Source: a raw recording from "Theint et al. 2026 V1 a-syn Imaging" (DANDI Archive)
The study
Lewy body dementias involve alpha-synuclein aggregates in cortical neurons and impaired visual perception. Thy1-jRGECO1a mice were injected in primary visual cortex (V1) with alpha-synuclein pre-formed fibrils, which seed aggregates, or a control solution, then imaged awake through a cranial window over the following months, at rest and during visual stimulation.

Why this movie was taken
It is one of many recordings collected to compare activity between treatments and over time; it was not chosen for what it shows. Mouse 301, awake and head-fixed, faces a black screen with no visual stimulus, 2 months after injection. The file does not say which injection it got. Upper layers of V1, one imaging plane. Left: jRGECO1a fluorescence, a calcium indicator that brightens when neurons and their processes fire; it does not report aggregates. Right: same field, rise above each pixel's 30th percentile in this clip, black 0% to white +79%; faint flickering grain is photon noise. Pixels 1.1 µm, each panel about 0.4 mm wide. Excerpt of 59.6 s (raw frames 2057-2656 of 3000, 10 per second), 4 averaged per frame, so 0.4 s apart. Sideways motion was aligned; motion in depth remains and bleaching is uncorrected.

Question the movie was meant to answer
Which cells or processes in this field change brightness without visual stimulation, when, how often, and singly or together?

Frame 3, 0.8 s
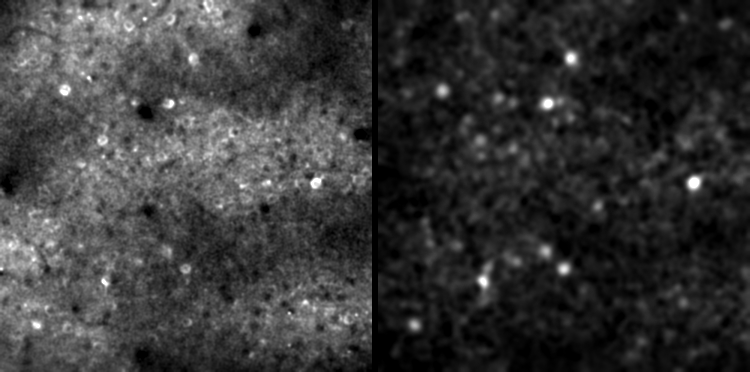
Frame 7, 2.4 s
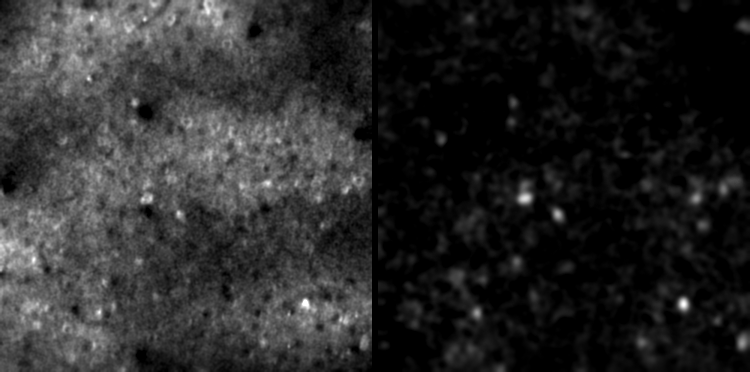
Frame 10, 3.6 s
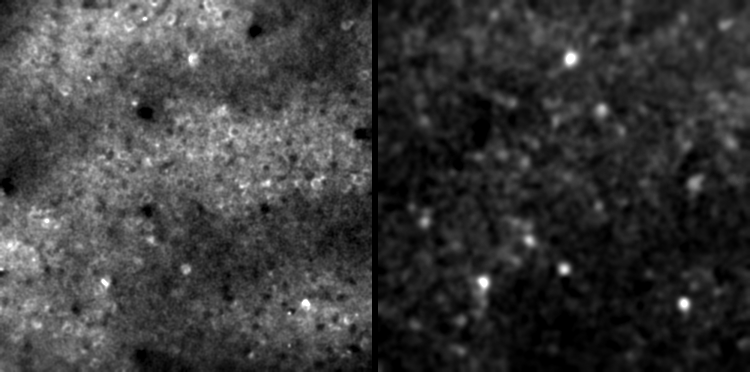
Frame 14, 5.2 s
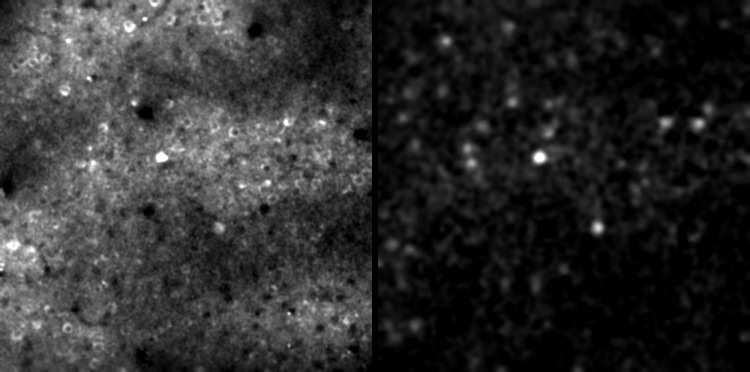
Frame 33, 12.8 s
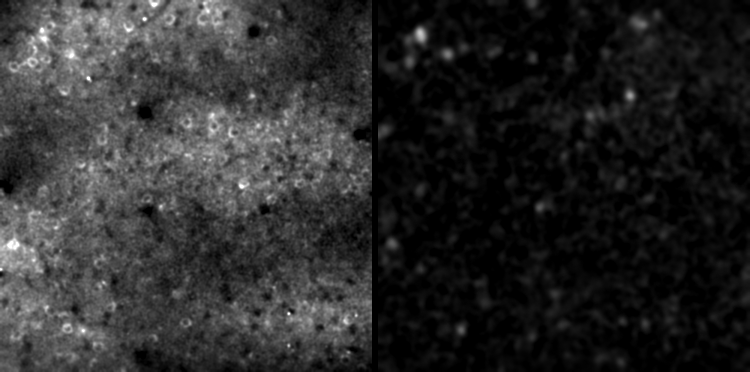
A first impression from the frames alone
Nearly the same set of scattered cells reappears 44 s later, when the brain is again displaced. The contact sheets show the upper-middle neuron, the lower-left cell with the stalk and the lower-middle neuron raised at the same tissue positions at 0.8, 3.6 and 48.0 s. The second upper-middle cell is raised at 0.8 and 48.0 s. The notes record displaced focus at all three times. One reading is a distributed ensemble recruited when the animal moves, since brain displacement often accompanies locomotion or posture change. The other is that the displaced plane cuts these same cells at a brighter level. Two members also fire together in sharp focus at 10.8-11.2 and 14.4 s, so motion cannot explain all of it. A movement-linked ensemble within the resting recording is a guess, but a specific and testable one.

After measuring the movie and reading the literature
Two or three scattered cortical neurons brighten together
In a resting mouse's visual cortex, three scattered nerve cells brightened together in four events in one minute, but only one of those events was free of image displacement, only two of the cells stay clearly linked in stable frames, and the last event, in a smeared frame, may be partly optical.

First, what could not be tested: depth (no stack), transient shape at 10 Hz and running or pupil. These are the tests the finding most needs, so its link to movement stays unproven.

Three cell bodies in resting visual cortex, 91-264 µm apart, brighten together in 4 events, 11 of 150 frames: 0.8-1.2, 3.2-4.8, 10.8-12.0 and 48.0 s. This exceeds a within-block shift null (2.8 frames, p=0.003). The reader's fourth cell is weak at 3.6 and 48.0 s. Nor does the whole early set return: of 7 regions strongly active early, 3 are raised at 48.0 s (p=0.014), and these are exactly the three cells; the other 4 are not.

Is it focus? Three of the 4 events fall in frames with reduced texture match. One does not: at 10.8-12.0 s texture and smear are normal and all three cells rise, the lower-left one weakly. The upper-middle and lower-middle cells also rise together at 14.4 s in normal focus. Conversely, 0 of 4 other displaced episodes (25.6-26.0, 38.0, 46.0, 50.0-50.8 s) recruit the triad. Smearing quiet frames as strongly as at 48.0 s changes these cells by at most 0.003 dF/F. Correlations survive removal of texture and smear (0.44-0.66).

Measurements that go the other way: in undisplaced frames after 13.6 s only the upper-middle and lower-middle cells stay linked (r=0.76); the lower-left cell does not (0.31, 0.19). Texture from inactive pixels still tracks the cells (0.57-0.74). At 48.0 s two cells lose about four fifths of their signal in one frame, and the lower-left cell turns from broken ring to solid blob in displaced frames. The population at 48.0 s also resembles other displaced frames (0.29-0.35), not only 0.8-1.2 s (0.52, 0.49). A nuclear template that seemed to favour focus failed its control.

So two neurons sharing calcium activity is well supported (about 85%), the third is likely (60%), and a true reactivation at 48.0 s is even odds. A general movement-linked ensemble is contradicted within this clip. Averaging four frames, single-plane imaging and the choice of a 60 s excerpt cannot create the clean events, but could shape the last one.

Recurring spontaneous ensembles in awake mouse visual cortex are established (PMC8376248); nothing new in kind remains. In other movies, a pattern shared across movement-like episodes appeared in 1 of 5, depth not excluded. The source paper was not readable and treatment is unknown, so nothing bears on synuclein.

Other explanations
1. Depth shift brings brighter parts of the same cells into the plane. For: 3 of 4 triad events are displaced; C's shape change; fast fall at 48.0 s; texture of frames 10-12 weakly recurs at 3 (0.17-0.19), 28-29 (0.11-0.14) and 121 (0.07-0.10). Against: event at 10.8-12.0 s and A+D at 14.4 s in normal focus; 0 of 4 other displaced episodes recruit the cells, though these may be shifts in another direction, since the sign of depth was not measured. Sole cause of all events: about 10%. Contributor at 48.0 s, or for C: about 50%.
2. Movement-linked ensemble (first reader). For: 48.0 s begins at a jolt and early events overlap an unsettled period. Against: 0 of 4 other displaced episodes; the cleanest event has no displacement; between-episode similarity r=0.040, p=0.065. A selective form about 12%; the general form is contradicted in this clip.
3. Chance. Held-out count 3 of 7, p=0.014; within-block null p=0.003. Chance for A-D under 5%; for the single 48.0 s coincidence about 20%, given post hoc choice.
4. In-plane smear, whole-field or neuropil rise. Smear simulation gives at most 0.003 dF/F; surround was subtracted and its rises are small. Under 3%.

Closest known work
Nearest: PMC8376248 (opened in part). Awake mouse visual cortex layer 2/3, spontaneous ensembles of co-active neurons that recur, some for weeks. Same: recurring scattered co-active neurons without changing stimuli. Differs: GCaMP, static blue screen, formal ensemble detection, no fibril model. What is left as new: nothing in kind; only this instance, in jRGECO1a and a mouse of unknown treatment.
PMC5030095 (opened in part): in darkness 28% of V1 excitatory neurons were locomotion responsive, 47% with visual stimulation. Same: a minority linked to movement without stimuli. Differs: running was measured.
PMC7318612 (opened in part): axial shifts of several microns during movement mimic activity, mainly in boutons. Same: the main rival. Differs: depth measured from a vessel marker.
PMC8643497 (opened in part): striatal fibril mice, somatosensory cortex, raised correlations during whisking and no group difference in stationary epochs. Same: fibril model, synchrony. Differs: area, seeding route, treatment known.
PMC5946730 (not opened; abstract): locomotion effects on V1 cell types in darkness.

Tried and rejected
- Dark-nuclei depth template: tracked A at r=0.66 and first favoured focus; restricted to quiet surroundings it fell to 0.21 and lost frames 28-29 and 121. Rejected as contaminated by active cells.
- Clipped inactive-pixel texture: still tracks A at 0.74; 0.46 in dark pixels. Cannot fully separate co-active processes from focus; kept as evidence against my reading.
- Liberal shift null replaced by a within-block null.
- Claim that a whole ensemble returns at 48.0 s: narrowed, 0 of 4 other early cells return.
- C as a firm partner in stable frames: narrowed, r 0.31 and 0.19.
- Could processing make it? Four-frame averaging cannot create co-brightening but hides rise shape and can mix in-frame motion, which matters at frame 121. Rigid alignment leaves depth and non-rigid motion; no residual rigid shift above 0.5 px. The clip is 600 of 3000 raw frames, so recurrence rate outside it is unknown, and the 30th-percentile baseline comes from this clip only. 0.03% of pixels saturate.
- Whole-frame smear index vs brightness: A -0.03, C 0.14, D 0.01.

